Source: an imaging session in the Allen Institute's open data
# A few degrees of gaze shift which cortical cells answer a familiar picture

For the first nine seconds of this mouse's task, one photograph flashed again and again, and certain cells in its visual cortex answered most of the flashes. Then the eye jumped by about four degrees. Those cells fell quiet, and others that had been almost silent began to answer every flash. Nothing on the screen had changed.

Such handovers, usually less complete, recurred through the hour that followed. In this patch of cortex, the direction of gaze on average predicted a cell's response to its favourite picture better than running, pupil size or whether the picture had just changed. The same cells also carried information that the mouse did not act on: they identified new pictures in a class of changes that the animal almost never reported. All measurements here come from one session in one mouse. Findings from other work and guesses about mechanism are marked as such.

## The circuit and the experiment

Excitatory neurons in layer 2/3 of the primary visual cortex, V1, receive visual input largely through layer 4 and pass their output to higher visual areas. Each is driven by a particular pattern in a small region of the retina, its receptive field. Local inhibition keeps most of them quiet most of the time. Earlier work found that superficial cells are less responsive than deeper ones in anaesthetised mice (O'Herron and colleagues, 2020), and that familiar pictures recruit fewer cells than novel ones (Garrett and colleagues, 2020).

This session combines superficial cells with familiar pictures. It follows 235 excitatory cells, 175 micrometres deep, in a four-month-old male that had seen the same eight photographs in 16 earlier sessions. The cells made the calcium indicator GCaMP6f and were imaged 31 times a second. Response sizes are percentage increases in fluorescence, an indirect measure of firing.

The head-fixed mouse watched a picture flash for 250 milliseconds every 750 milliseconds, with grey between, and earned water by licking when the picture changed. About one flash in twenty was skipped. Five minutes of grey screen came before and after the hour-long task, and a 30-second film then played ten times. The mouse reported 137 of 307 changes and licked at only 2 of 42 sham changes. It ran about a kilometre, braking to drink, then stopped a minute before the task ended and mostly stood still thereafter.

The picture code was sparse. Fifty-three cells (23%), called picture cells below, gave a reliable average response above 1.5% to some picture, and 43 of them did so for just one of the eight. A 1% cutoff would admit about a third of the cells. The ten most active cells supplied 45% of all the firing inferred during the task.

## Gaze shifts activity among the cells

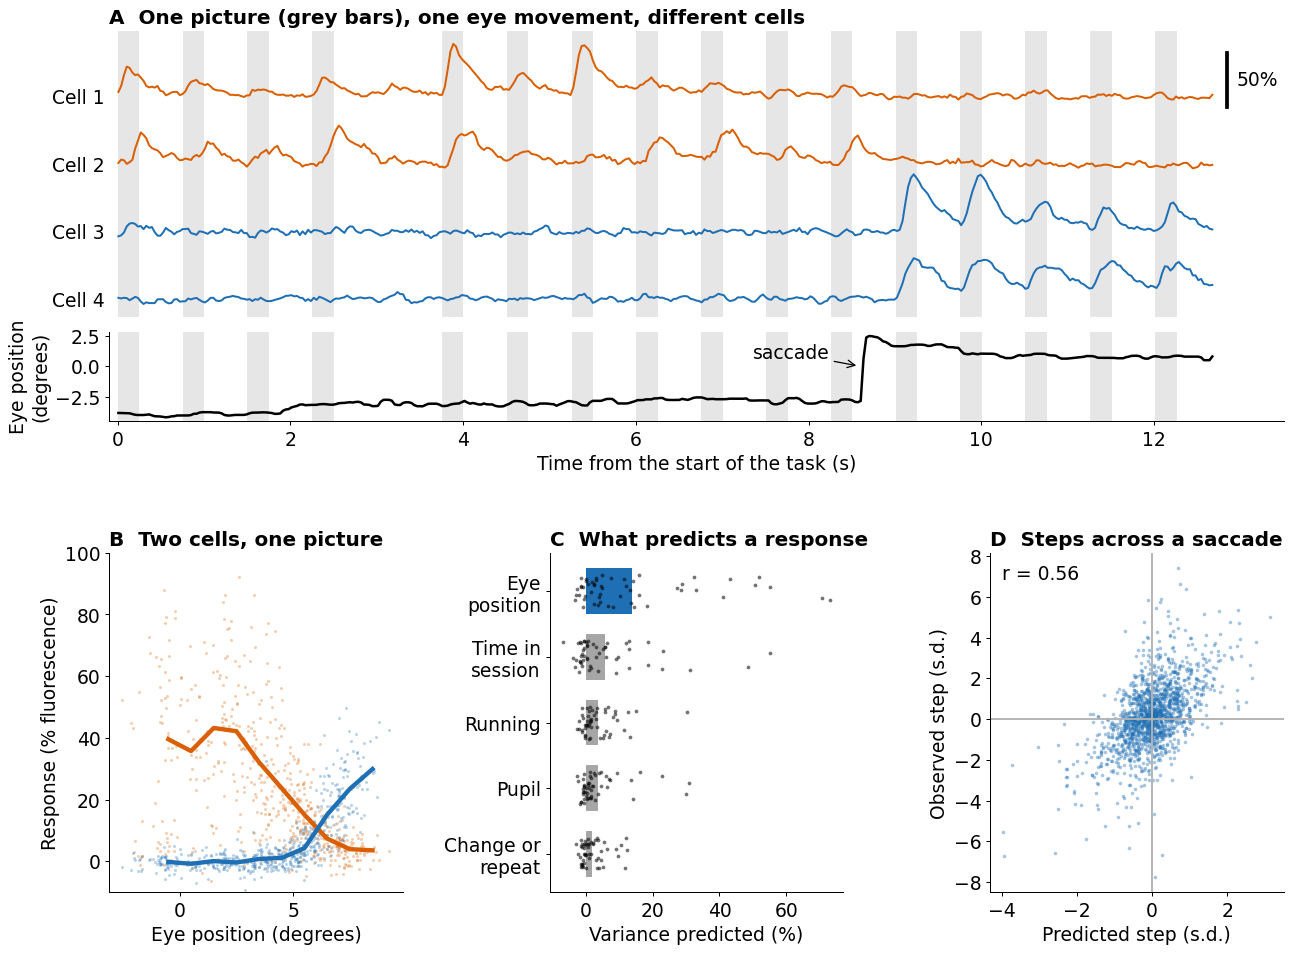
**Cells that share a favourite picture can want it in different places.** Panel A shows the opening handover in four cells. Such rapid eye movements, or saccades, occurred about 830 times in the hour, and horizontal gaze ranged over roughly eight degrees. These angles rest on an assumed eye geometry and may be underestimates.

That small range was enough to switch some cells on and off. The two cells in panel B preferred the same photograph. Across three degrees of gaze, one cell's response climbed from 1% to 24% while the other's fell from 24% to 4%. Of the 53 picture cells, 37 depended on eye position after allowing for running, pupil size, licking, brain movement and time in the session. Sixteen leaned towards one side and 21 towards the other, so gaze redistributed activity among the cells. Across four degrees, about two-thirds of picture cells changed their response at least twofold, yet about three-quarters kept the same favourite picture.

Eye position predicted an average of 14% of the flash-to-flash variance in a cell's response, judged on trials set aside for testing (panel C, one dot per cell). Time in the session predicted 6%, running and pupil size about 3.5% each, and the distinction between changes and repeats 2%. Cells differed greatly. Gaze accounted for little in many of them, but for more than 40% in seven cells and 73% in the most extreme.

Slow drift cannot produce this, because cells switched from one flash to the next. Across 231 saccades between two flashes of the same picture, each cell's gaze preference predicted the step in its response (panel D; correlation 0.56, against at most 0.18 in shuffles). Saccades in one direction tended to accompany acceleration and those in the other braking, yet the prediction held equally for both.

The likely mechanism is simple. An eye movement slides a different piece of the photograph into each receptive field, and a cell with a high firing threshold turns a modest change of input into a large change of output. A separate signal about eye position could also contribute, since receptive fields were not mapped. A readout that had learned from all gaze positions named the picture on 70 to 81% of flashes across the range, where chance is 12.5%. One that had learned at a single side of the range fell from about 80% there to about 50% four degrees away, so the code only partly carried over.

**A saccade refreshes the response to an old picture.** Cells that respond at picture onset together gave 1.56 times as much on the flash after a saccade as on the flash before, though the median cell gained only 1.3-fold. A real change of picture gave more, 1.68 times an ordinary repeat for the same cells together. The boost appeared for both saccade directions, so it did not require faster running, and it was largely confined to each cell's favourite picture. Probably the shifted picture reaches synapses that the preceding flashes had not tired. V1 is also known to receive a non-visual saccade signal from the thalamus (Miura and Scanziani, 2022). Here saccades on a plain grey screen raised the fluorescence of the surrounding axons and dendrites by 0.5%, although the screen's edges could have supplied a visual cue.

One might expect the mouse to mistake this refreshed response for a change. It did lick wrongly on 17% of eligible flashes after a saccade, against 3% with the eye still. But all 21 of those licks followed saccades in the braking direction, and in 20 the mouse was already slowing. None followed the 40 saccades in the other direction. The eye movement may simply have been part of preparing to lick. A boost of this size in these cells was not sufficient to trigger a report.

**Gaze explains part of a slow change in the code.** Typical eye position crept from 1.5 to 5.3 degrees between the start and end of the task. One cell's response grew sixfold from the first third to the last, but only 1.3-fold when compared at the same eye position. About three degrees of gaze altered the code as much as twenty minutes did. Population patterns evoked by the same picture within five minutes had an average similarity of 0.19 (on a scale where 1 is identical) when gaze matched, 0.14 when it differed by two to four degrees, and 0.04 in the rare cases beyond six. Patterns more than twenty minutes apart at matched gaze scored 0.15.

Gaze was not the whole story. The median onset cell fell to 44% of its early response, and to 56% at matched gaze, while resting fluorescence fell by less than 2%. Habituation or waning thirst could explain this fade, and the mouse's detection rate also fell, from about a half to a third. A shift of focus may contribute, since the tissue slid sideways by more than a cell's width. But the response of the surrounding axons and dendrites, which should depend little on focus, fell by about a third too. Behavioural state is known to contribute to apparent drift in visual codes (Sadeh and Clopath, 2022), and in this mouse eye position was one concrete source.

## Each flash sends two waves through the cells

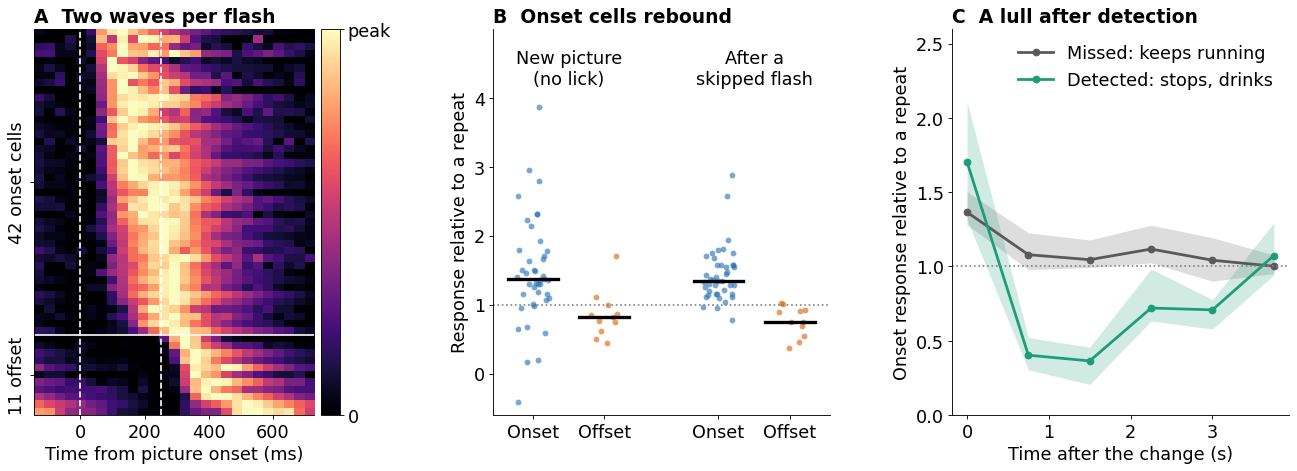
**Separate cells mark a picture's arrival and its departure.** Of the picture cells, 42 responded mainly at onset (panel A; dashed lines bound the flash). They reached half their peak at a median of 94 milliseconds, with a range of about 50 to 200. Their average order was highly repeatable, with a rank correlation of 0.94 between two halves of the flashes.

The other 11 stayed quiet while the picture was present and fired when it vanished, reaching half their peak a median of 68 milliseconds after offset. Only one cell met the criterion for both waves. The offset cells included the strongest picture response in the field, with an average peak of about 50%. They were selective enough that these 11 alone identified the vanished picture on 44% of flashes. They did not fire at the usual time when a flash was skipped, so they need a real picture and do not just follow the rhythm.

The two groups treated repetition differently (panel B). On changes that drew no lick, so that drinking could not interfere, the median onset cell gave 1.36 times its response to a repeat. After a skipped flash, the same old picture gave 1.35 times the usual response, and 39 of 42 cells increased. An extra three-quarters of a second of rest was thus worth about as much as a new picture that the mouse ignored. Offset cells showed no such recovery. Their corresponding values were 0.82 and 0.75, and only 2 of 11 increased in each case, although the dip after a skipped flash vanished when the mouse did not lick. As a group they also escaped the hour-long fade, keeping 96% of their response at matched gaze, though with wide scatter.

Onset cells behave as expected if their input synapses weaken with use and recover within seconds, a mechanism proposed as the short-term memory for this task (Hu and colleagues, 2021). The mouse's errors fit that account. It licked on 22% of flashes that followed a skipped one, against 4% of ordinary repeats, and almost never during the gap itself. As a guess, offset cells are inhibited by their picture and fire on release. Alternatively, the return to grey may supply the local contrast they prefer. Because flash length never varied, a very late onset response cannot be strictly excluded.

**The cells quieten just after a successful detection.** On the two flashes after a reported change, onset responses fell to 40% and 36% of an ordinary repeat, recovering by about four seconds (panel C; shading shows uncertainty across cells). Offset cells dropped too. After an ignored change there was no lull, so repetition alone does not cause it. The eye stayed open, gaze moved less than a degree on average, and the lull was no deeper when the brain shifted more.

During the lull the mouse had braked from over 30 centimetres per second to about 2 and was drinking. Running is known to amplify V1 responses (Niell and Stryker, 2010), and losing that amplification probably contributes. It seems to explain only part of the drop, because other moments of near standstill during the task left responses at 72%. Braking, licking and reward occurred together too often to be separated.

## The cells register changes that the mouse ignores

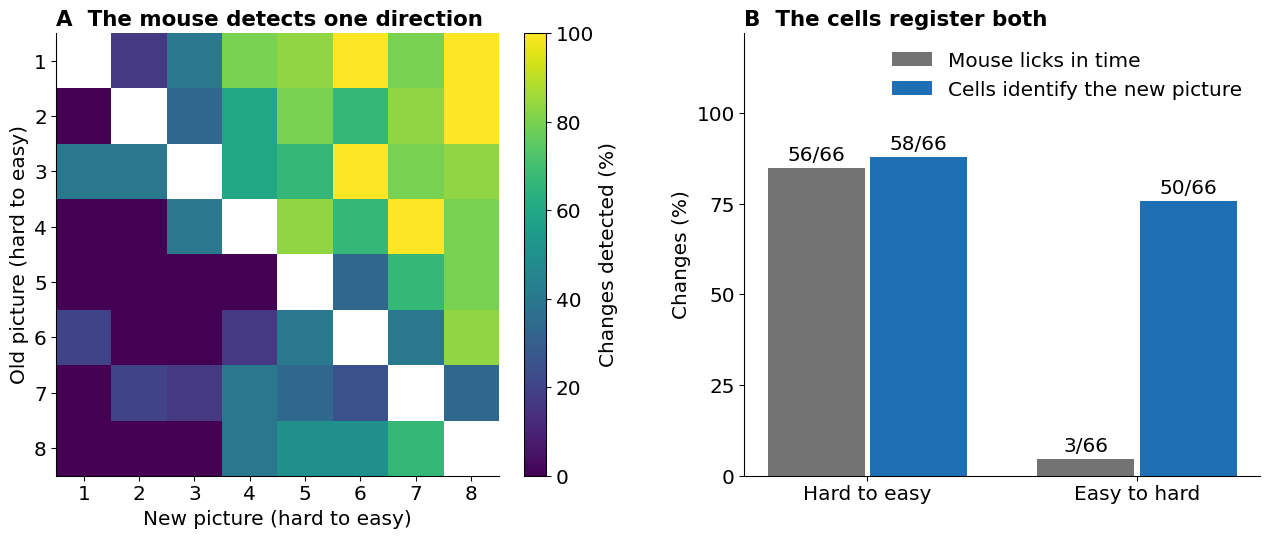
**Detection ran in one direction, while the cortical code worked in both.** The mouse reported changes to four easy pictures 62 to 79% of the time, and changes to three hard pictures only 8 to 18% of the time. Pictures that were easy to arrive at were also hard to leave (panel A). Going from a hard picture to an easy one drew a timely lick on 56 of 66 trials, against 34 of 67 from one easy picture to another. Going from easy to hard drew 3 of 66. The groups were defined from this behaviour, and the same ones emerged in each half of the task. The animal acted as if it ranked the pictures on a single scale and reported steps upward.

The cells had no comparable blind spot (panel B). Their activity on a single flash identified the new picture on 58 of the 66 hard-to-easy changes and 50 of the 66 easy-to-hard ones. On the latter, it pointed to the old picture only once. Over all changes, the cells were right on 88% of those the mouse reported and 83% of those it missed. Most misses therefore happened with the needed information present in layer 2/3.

Asymmetric detection is known in this task, and a model with depressing synapses partly reproduces it (Hu and colleagues, 2021). A plausible guess is that downstream circuits watch for a rise in total activity, and overlook a switch to a different but weaker set of cells. The evidence here is mixed. Easy pictures tended to drive onset cells harder (correlation 0.66), but with eight pictures that could be chance, and the easiest picture of all drove this patch weakly. Onset cells responded more to reported changes than to ignored ones, 1.70 against 1.36 times a repeat. Once both the old and new pictures were accounted for, though, activity tracked single choices weakly at best, with correlations of 0.02 for fluorescence and 0.21 for inferred firing. This patch sees only a small part of the screen, and the decision may rest on other parts.

## The quiet majority

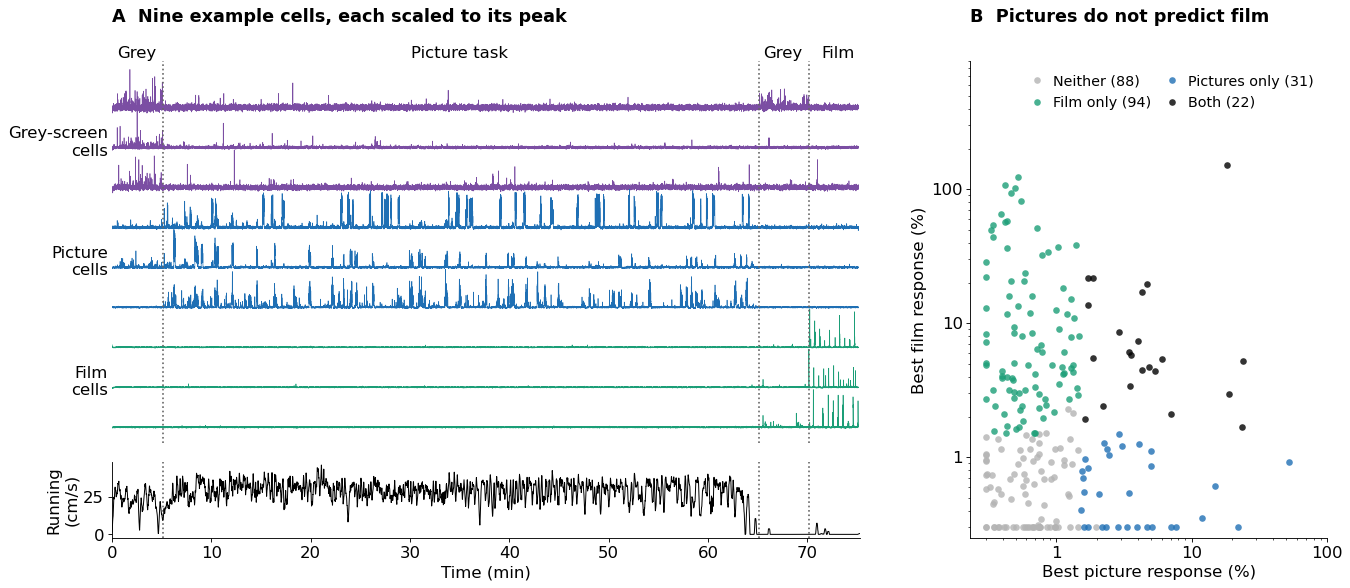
**Most cells that ignored the pictures were responsive or active at other times.** The film reliably drove 116 cells (49%) and raised inferred firing to 3.5 times its level in the task, even though the mouse was nearly motionless. Three cells whose best picture response averaged only about 0.5% reached over 100% at particular moments of the film (panel A, green). Responding to pictures did not predict responding to the film (panel B). It recruited 42% of the picture cells and 52% of the rest. Narrow selectivity is the likely reason, since a moving scene offers each receptive field far more patterns than eight stills do. Lower familiarity, the change of behavioural state and drift in focus could all add to the difference.

Six cells preferred a blank screen. They produced 7.6 calcium transients per minute during the opening grey period and 0.4 per minute during the task, with the mouse running in both. Together they gave 43 transients in the last minute of grey, 9 in the first minute of pictures and 1 in the second. They were probably held down by inhibition that the flashes recruit. Consistent with this, three of them were among the only seven cells whose fluorescence rose during skipped flashes, and all seven rises were under 2%. What looks like a signal for a missing picture may, in such cells, be background firing starting to return. Only one of the six resumed strongly in the closing grey period, when the mouse was still and ten other cells became active instead.

Eighty-eight cells (37%) met the response criterion for neither the pictures nor the film. All but two produced at least five clear transients during the session, so they were alive and able to fire. Seventeen responded when only the first flash of a new picture was considered, as did 13 film cells. These may be cells that adapt almost completely after one presentation. Gaze hid other responses: across the field, more than twenty cells outside the picture group answered a picture over a narrow range of eye positions. The rest may prefer patterns, or positions of a pattern, that this session never supplied.

## What this says about the circuit

In this mouse, each well-learned photograph drew on a small pool of cells in upper V1. Which of them answered most depended on where the eye pointed, and the strength of their answer depended on the last second or two of stimulation and on whether the animal had just stopped to drink. A second, smaller set of cells reported the picture as it disappeared. Through all this the population kept enough detail to name most pictures from one flash, including those the mouse let pass. A reasonable guess is that many misses arose in how such activity was read out.

